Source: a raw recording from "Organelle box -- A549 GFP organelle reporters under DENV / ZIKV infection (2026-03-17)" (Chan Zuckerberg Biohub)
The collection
Live A549 human lung adenocarcinoma cells, each well carrying one GFP-tagged organelle marker, were imaged in 3D every 6 hours on a spinning-disk confocal, in two uninfected control wells, a Dengue virus well and a Zika virus well. It allows organelle markers and cell form to be compared across these conditions.

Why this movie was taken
It is one of several fields from the Zika virus well D3 with the ACTB marker; nobody chose it for what it shows. Left: GFP-tagged ACTB (beta-actin), a marker for the actin cytoskeleton, as a maximum projection that may not span the whole cell depth, shown at gamma 0.7 with fixed contrast; the brightest parts can saturate. Right: label-free phase, one plane, reconstructed from brightfield. Five frames, at 0, 6, 12, 18 and 24 h after the first; filming began a few hours after virus was added, and the dose is not given. Scale 0.353 µm per pixel. No channel reports which cells are infected. Cells can move, divide or detach unseen between frames, and bleaching, drift and focus are not corrected.

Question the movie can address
In a well given Zika virus, what happens, if anything, to the GFP-actin signal and to the shape, number and arrangement of the cells over 24 h?

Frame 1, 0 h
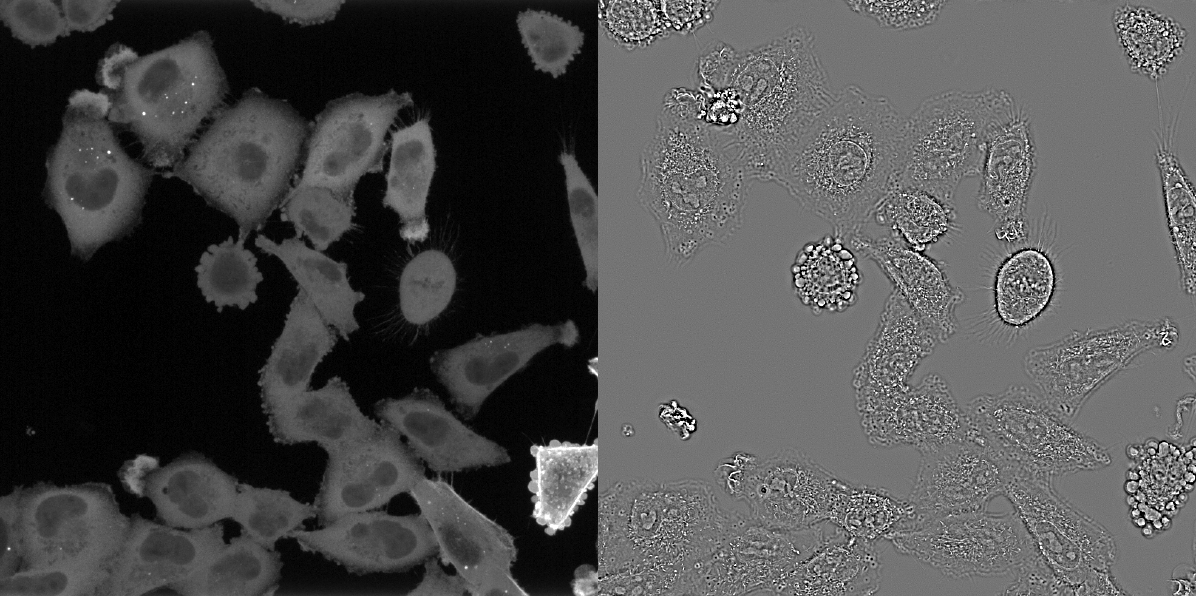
These A549 lung carcinoma cells build their shape from beta-actin, which cycles between soluble monomers and filaments that support the cortex, push out lamellipodia and, with myosin, contract. GFP-ACTB reports both pools. Zika virus enters by endocytosis and replicates on ER membranes; in other work, it draws actin filaments toward the nucleus by 24 h (PMC10766649), and A549 cells given about one infectious unit each begin to round at around 24 h and have detached by about 60 h (PMC9431523). The experiment asks whether actin and cell form change over that period, but nothing here identifies infected cells.

A few hours after virus addition, most cells are spread, in loose chains and patches that cover about half the field. Their GFP-ACTB is mostly diffuse, probably a large monomer pool plus unresolved filaments, and is lower in the nuclei; stress fibres are scarce. Small protrusions fringe many edges, and several cells carry an actin-rich cap at one end, perhaps a ruffle or a retracting tail. One cell is in mitosis, probably metaphase: it has rounded into a smooth oval, retraction fibres still tether it, and a central bar that excludes GFP fits aligned chromosomes. At least three cells bleb heavily: one rounded, one isolated and only partly spread, and one angular with intense actin along straight edges. Blebbing implies cortical contraction or weakened membrane attachment, and could reflect stress, early death or incomplete spreading. A similar blebbing cell is present at this time in an uninfected well, so it cannot be assigned to Zika.

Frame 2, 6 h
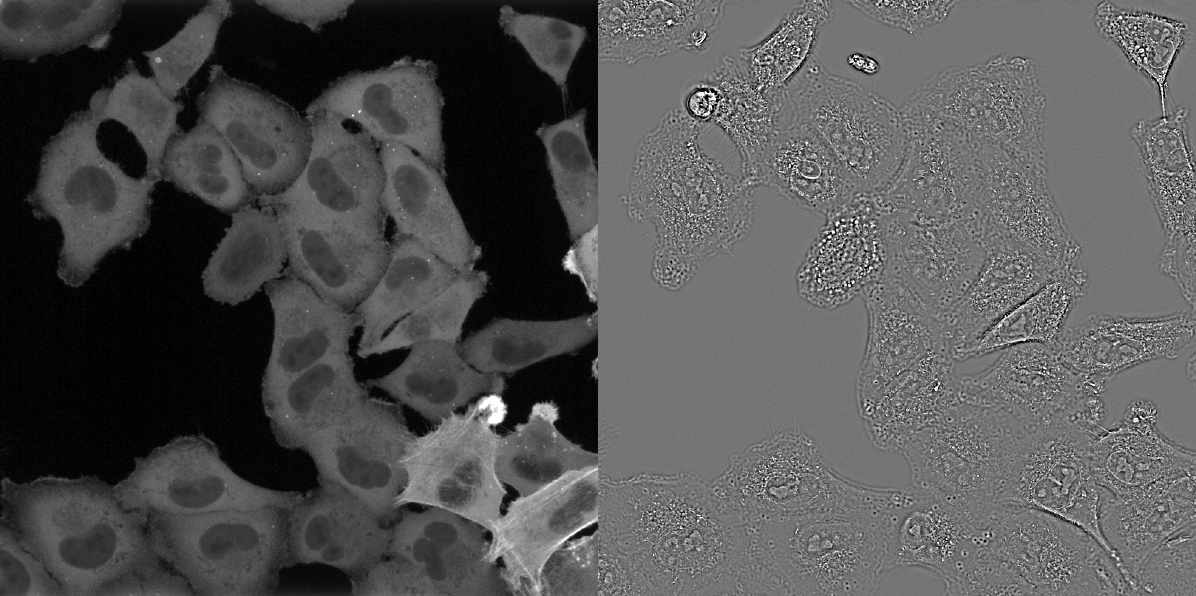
The cells have spread and closed ranks, turning loose chains into a more continuous sheet with smaller gaps, as crawling and newly formed contacts would produce; cover rises from about 47% to 62% of the field. The metaphase cell is gone, and two adjoining cells near its former place are probably its daughters, respread after division, though six hours hides the steps.

Where the rounded cell blebbed there is now a larger, smoother oval cell. The isolated blebbing cell has likewise become a smooth-edged triangle, tethered by a thin strand to a neighbour below. If these are the same two cells, their blebbing was reversible, which favours incomplete spreading or recovery from rounding over death. The angular blebbing cell is no longer recognisable. Nearby, two strongly labelled cells carry clear stress fibres and bright, taut edges, so their actin is bundled and probably under myosin tension; dense actin caps, perhaps ruffles or retracting ends, top one of them and a neighbour. One of the fibre-bearing pair might be the angular cell respread, but its identity is uncertain.

Most other cells keep diffuse GFP-ACTB, and there is no widespread rounding or loss. Any infection has yet to produce an obvious cytopathic effect here.

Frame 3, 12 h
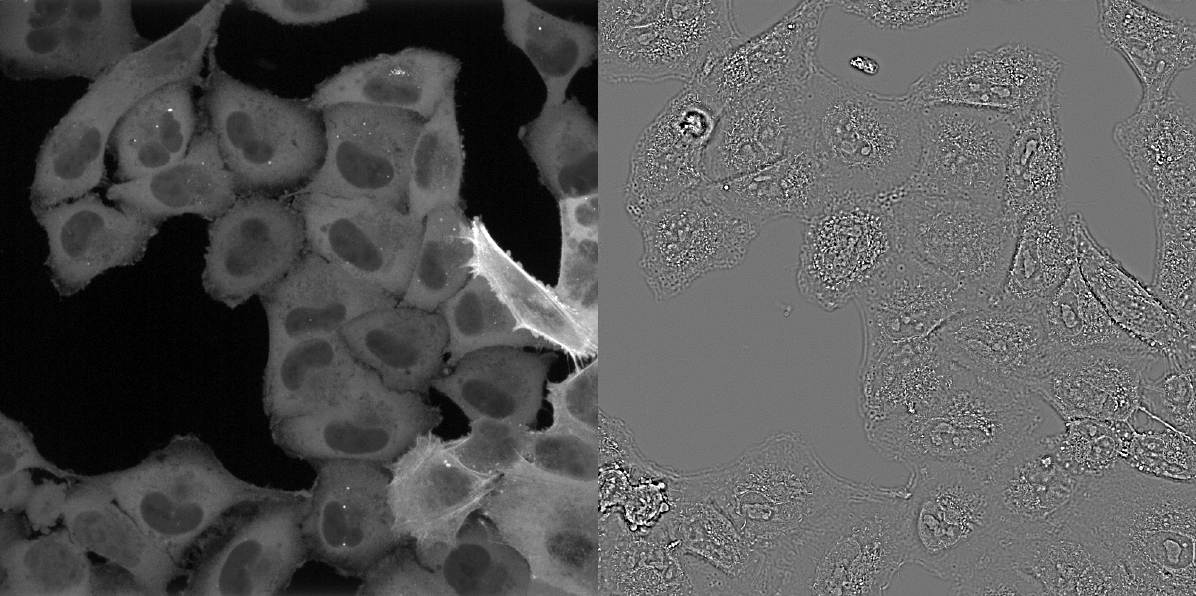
The cells keep spreading into open substrate, raising cover from about 62% to 72% of the field. The small hole within one group has closed, although a large open area beside the sheet remains. That group appears to hold an extra cell, from division or migration. The smooth oval cell has flattened further against its neighbours, supporting recovery rather than death.

Actin organisation still differs sharply between cells. The two bright actin-rich caps have gone, fitting transient ruffles or retracting ends. A stress-fibre-bearing cell persists near their former site, while a spindle-shaped one, newly in view, has taut edge bundles, retraction fibres and small marginal blebs, suggesting high contractility. It probably crawled in from outside the field. Most others keep diffuse GFP-ACTB, so there is no field-wide shift toward filaments.

At the edge of the lower group, a rough, lobed cluster has appeared in phase over small rounded GFP-positive bodies. It could be a dying, fragmenting cell, or one that settled there. A single case cannot be attributed to Zika.

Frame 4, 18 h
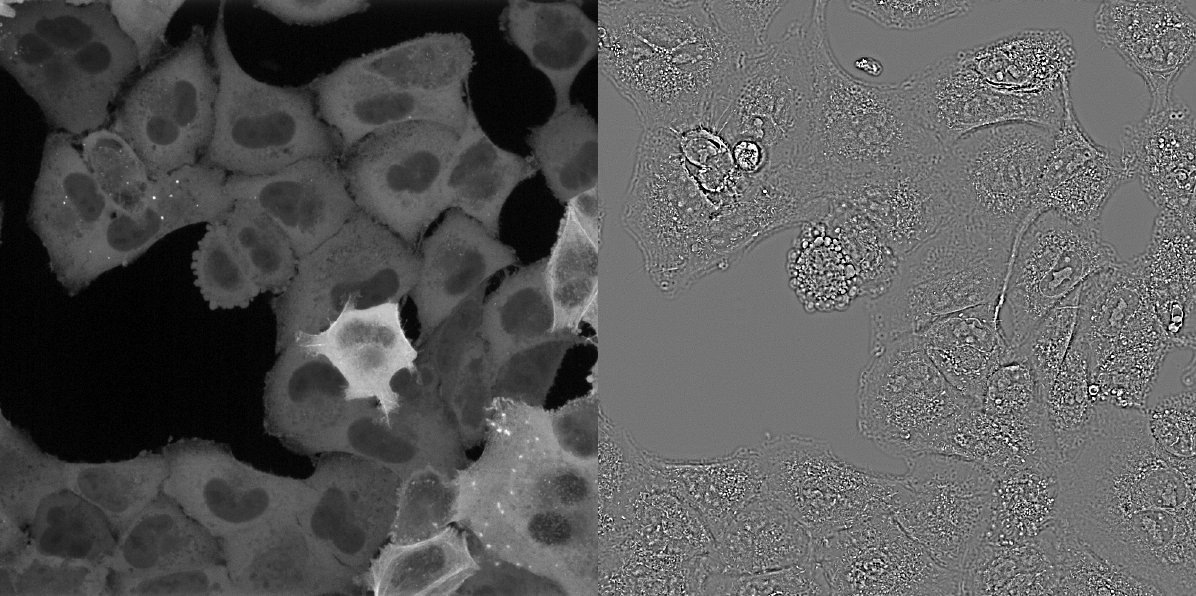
The sheet keeps spreading without thinning out: cover reaches about 77% of the field, and a cell has bridged an open channel to its neighbour, leaving a rounded hole. There is still no widespread cytopathic loss.

Where the oval cell lay, two cells now press together. One has rounded up and is ringed with blebs; its flatter neighbour has only small marginal bumps and a two-lobed nuclear shadow like the oval cell's at 12 h. The neighbour is therefore probably the oval cell, and the blebbing one a newcomer, but daughters of an unseen division would look similar. Recurrent contraction in one cell is not established.

The contractile spindle cell has left its place, and a compact, star-shaped cell with strong GFP-ACTB now sits among and partly over the central cells, its tapered arms ending in fibrous tips. It may be the spindle cell after crawling about 60 µm, but another bright cell with taut edges, at the field's margin, is also a candidate. Below, a broad, strongly labelled cell with two nuclei carries bright puncta, perhaps actin patches or aggregates, rather than conspicuous stress fibres.

In another group, a small refractile cell has appeared on top of its neighbours, with a GFP-bright rim, thin retraction fibres and a sharply outlined GFP-poor crescent inside. It could be a cell rounding up under stress, or one that crawled there. The lobed cluster has gone, probably detached or moved away. Most cells keep diffuse actin, so these remain individual changes not attributable to Zika.

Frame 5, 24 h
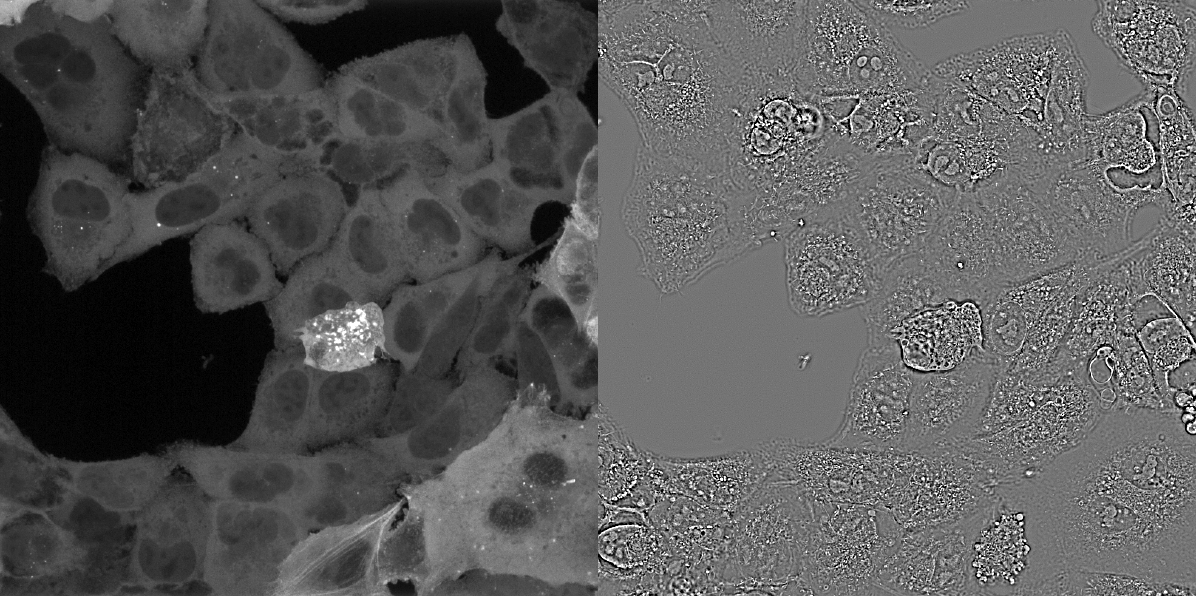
Cell structure has now changed in several cells at once. Smooth, sharply outlined pockets, many of them GFP-poor, lie beside or curve around granular perinuclear bodies. One cell has a crescent half encircling its centre, and others hold clusters of rounded holes. They could be swollen vacuoles, macropinosomes, or spaces left as cells contract and overlap. Zika induces large ER-derived vacuoles in other cell types (PMC6971992), but nothing here identifies the pockets or shows which cells are infected. Refractile outlines and coarse texture in phase occupy more of the cell area than at 18 h, as thicker, more vacuolated or more contracted cells would produce.

The star-shaped cell has apparently collapsed. A compact, blocky cell at its site has lost the long arms, its nucleus is obscured, and GFP-ACTB is concentrated in bright clumps. Probably its cortex contracted and actin gathered into aggregates or dense patches, as in stress or early death. Among the upper cells, another has become lobed and refractile, with rough GFP-ACTB and no clear nuclear shadow, and a small cell beside the stress-fibre-bearing one is knobbly in phase.

Where two cells pressed together at 18 h, a single smooth-edged cell with a two-lobed nucleus is recognisable. It resembles the neighbour that was not ringed with blebs, so it does not show that the blebbing cell recovered; that cell may have left, detached or respread. The broad bright cell keeps its diffuse actin but has somewhat fewer bright puncta, suggesting that some were transient. Cover still rises, to about 82% of the field, so the sheet remains largely intact with no widespread actin collapse by 24 h.

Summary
A549 cells shape themselves by balancing actin-driven spreading and crawling against myosin-powered contraction at the cortex. GFP-ACTB reports both monomers and filaments, so its diffuse signal in most cells does not measure filament content. At 0 h the cells formed loose chains and patches; one was rounded in probable metaphase and at least three blebbed. By 6 h two of the blebbing cells had apparently smoothed and spread, and two adjoining cells near the mitotic site were probably daughters. Cell cover rose steadily from about 47% to 82% of the field and the number in view from roughly 30 to 45, through spreading, division, immigration or a mixture, although a large open area remained.

A few strongly labelled cells behaved differently, with stress fibres and taut edges at 6 and 12 h. At 18 h one was star-shaped, and at 24 h a compact cell full of bright clumps lay at its site. At 18 h a blebbing cell lay against a probable survivor of the earlier blebbing, and at 24 h only one smooth cell was recognisable there. At 24 h several cells had sharply outlined, often GFP-poor pockets, and at least one more had turned lobed and refractile.

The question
Partly. The population became more numerous and continuous, with no widespread rounding, loss or actin collapse through 24 h. Clear changes in actin organisation were confined to individual cells: stress fibres at 6 h, puncta at 18 h and a clumped, contracted cell at 24 h. Diffuse GFP-ACTB dimmed by about a fifth over 24 h, but it also fell by 5 to 14% in two uninfected fields, so bleaching or thinning may account for much of it.

The late change in phase is the best candidate for an effect of the Zika well. High-contrast outlines and coarse texture rose from about 3% of cell area at 12 h to 9% at 24 h here, and from 4–5% to 13–15% in two other Zika fields, one of which also showed rounded and fragmenting cells and new gaps. In two uninfected fields that reached a similar cover it fell to about 2%, and in one Dengue field it rose only from 5% to 7%. This fits early injury in the Zika well, but there is one well per virus, its fields are not independent, the dose is unknown and infected cells are unmarked, so the virus is not shown to be the cause. In other work, A549 cells at a high dose begin to round at around 24 h after infection (PMC9431523), which is compatible. Six-hour gaps also leave cell identities and fates uncertain.

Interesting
1. Pockets with smooth, sharp outlines occupy several cells at 24 h, with one crescent visible at 18 h, and many match GFP-poor areas. They are also conspicuous in another Zika field, fewer in a third, and rare in the two uninfected fields. They could be vacuoles, which Zika induces from the ER in other cells (PMC6971992), or macropinosomes, or spaces around contracting and overlapping cells. Fairly sure they are real and commoner in these Zika fields; unsure of their identity. Test: image membrane, ER and endosome markers with viral envelope staining, and count pockets blind in replicate infected and uninfected wells.

2. Heavy blebbing at 0 h gave way to smooth spreading in two cells, and an uninfected field also contained a blebbing cell at 0 h. Blebbing may therefore often mark rounding or respreading, with cortical tension high or membrane attachment weak, rather than death. Moderately sure, since identity is inferred from position; whether any cell blebs twice is unresolved. Test: film every few minutes with a death dye and active-myosin reporter, then inhibit ROCK.

3. The strongest GFP-ACTB cells here often carry stress fibres or taut edges. Extra actin expression might promote bundling, or contractile cells might simply be thicker and brighter. Moderately sure of the association in this field, but an even brighter cell in an uninfected field was broad and flat without obvious stress fibres; the cause is unknown. Test: compare GFP level with phalloidin staining and traction force, including unlabelled cells.

